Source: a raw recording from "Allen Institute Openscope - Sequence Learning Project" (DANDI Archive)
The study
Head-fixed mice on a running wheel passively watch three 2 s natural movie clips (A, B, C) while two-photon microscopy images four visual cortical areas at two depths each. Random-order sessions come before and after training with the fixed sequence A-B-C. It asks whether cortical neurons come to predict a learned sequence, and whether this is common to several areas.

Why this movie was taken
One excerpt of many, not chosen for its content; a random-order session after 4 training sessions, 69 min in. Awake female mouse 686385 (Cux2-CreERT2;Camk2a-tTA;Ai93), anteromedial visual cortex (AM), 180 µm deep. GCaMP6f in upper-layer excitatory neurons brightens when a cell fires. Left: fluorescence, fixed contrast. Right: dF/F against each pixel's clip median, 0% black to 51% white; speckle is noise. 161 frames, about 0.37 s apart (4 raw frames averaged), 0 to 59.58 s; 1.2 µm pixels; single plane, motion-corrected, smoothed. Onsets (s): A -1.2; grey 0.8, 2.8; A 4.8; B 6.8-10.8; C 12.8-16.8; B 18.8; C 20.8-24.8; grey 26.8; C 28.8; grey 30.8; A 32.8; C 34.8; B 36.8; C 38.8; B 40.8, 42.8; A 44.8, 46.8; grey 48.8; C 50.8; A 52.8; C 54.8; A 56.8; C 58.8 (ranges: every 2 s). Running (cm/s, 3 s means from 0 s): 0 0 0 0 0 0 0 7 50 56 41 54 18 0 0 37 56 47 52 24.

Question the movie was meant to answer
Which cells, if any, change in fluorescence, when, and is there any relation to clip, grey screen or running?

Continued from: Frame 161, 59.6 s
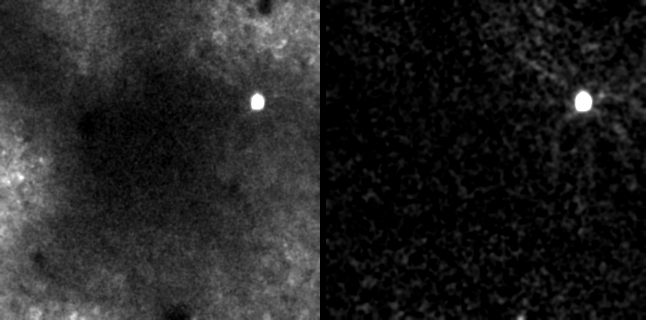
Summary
In AM's upper layers, excitatory neurons spike in brief bursts. Calcium enters through voltage-gated channels, brightens GCaMP6f, and is cleared in under a second to several seconds. Activity was sparse: most tissue stayed near baseline while single cells fired at different moments. One intensely active neuron burst at 0 to 0.4, 7.4 and 59.6 s, during A, B and C. Each burst put calcium into processes on several sides, probably through back-propagating spikes, and its soma took seconds to recover after the first two. A neuron at the upper edge of the dark centre fired late in all seven Bs (for example 10.4, 12.7, 20.9 and 44.7 s), and a weaker patch beside it rose earlier in all seven. A lower-edge neuron peaked 0.8 to 1.1 s into every A whose middle was filmed (5.6, 33.9, 45.8, 47.7, 53.6, 57.7 s). A neuron beside a vessel rose at all four changes from a clip to grey. Running from about 22 to 39 s, and again from about 45 s, brought scattered bursts, including several cells close together near 32 s, but no sustained population rise.

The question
The movie answers this largely for single cells. Clip is the clearest relation. The late-B cell peaked about 1.6 to 2.1 s into B on seven of seven presentations, whatever clip came next. The mid-A cell responded in six of six As, in still and running mice; it was also fading 1.2 s into the A under way at 0.0 s. In a training session of the same area seven days earlier, the matching cells fired at the same moments of B and A, so these preferences were stable. A lower-left cell often rose as B ended, and a border cell late in several As. I found no reliable C cell. Grey matters as a change: the vessel-side cell rose after A or C gave way to grey (1.1, 27.2, 30.9 and 49.2 s) but not when grey followed grey. Running was not needed and recruited no lasting activity. One lower-left cell fired clearly only while the mouse moved (31.7, 37.2, 51.8 s), which is suggestive. Large surveys find that AM activity in fact often falls with running [PMC8967903]. Brief field-wide haze followed clip changes at rest too, and added similar light to bright and dark tissue, so it is not good evidence of population firing. One minute cannot test learned prediction.

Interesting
1. *Moments within clips.* The patch peaks about 1.0 to 1.5 s into B, the late-B cell near B's end, and the lower-left cell just after it, so different cells may encode successive features. I am confident of the first two, less of the third. Average many repeats, then reverse or cut the clips: feature-driven responses should move with the feature, while elapsed-time responses should not.

2. *Cells that mark a change.* Besides the clip-to-grey cell, an upper-edge cell fired at the start of B on all three Bs that followed C (19.0, 37.2, 41.0 s), weakly or not at all when B followed B, and not on the one B that followed A. Adaptation, contrast with C, or surprise at an untrained order could explain this. The numbers are too small to choose; compare many C-to-B and A-to-B changes before and after training.

3. *Ordered calcium clearance.* After two bursts, thin dendrites lost proportionally more signal in one frame than the thick process, and the soma cleared last. Surface-to-volume ratio could set this order, leaving dendrites ready for new input sooner. The order is fairly certain, the cause is not. Fast imaging with electrical recording and a less saturating indicator would test it.

4. *One unusually bright, bursting neuron.* Its soma stays bright between bursts and looks filled, where some neighbours show rings. The same cell was bright and bursting seven days earlier, so this is lasting. It could be a naturally very active cell, or one overloaded with sensor and buffering calcium slowly. Population-wide epileptiform events were seen in one of seven mice of this genotype [PMC5604087], but here the neighbours did not join in. A structural stack and targeted patch recording would help separate these.

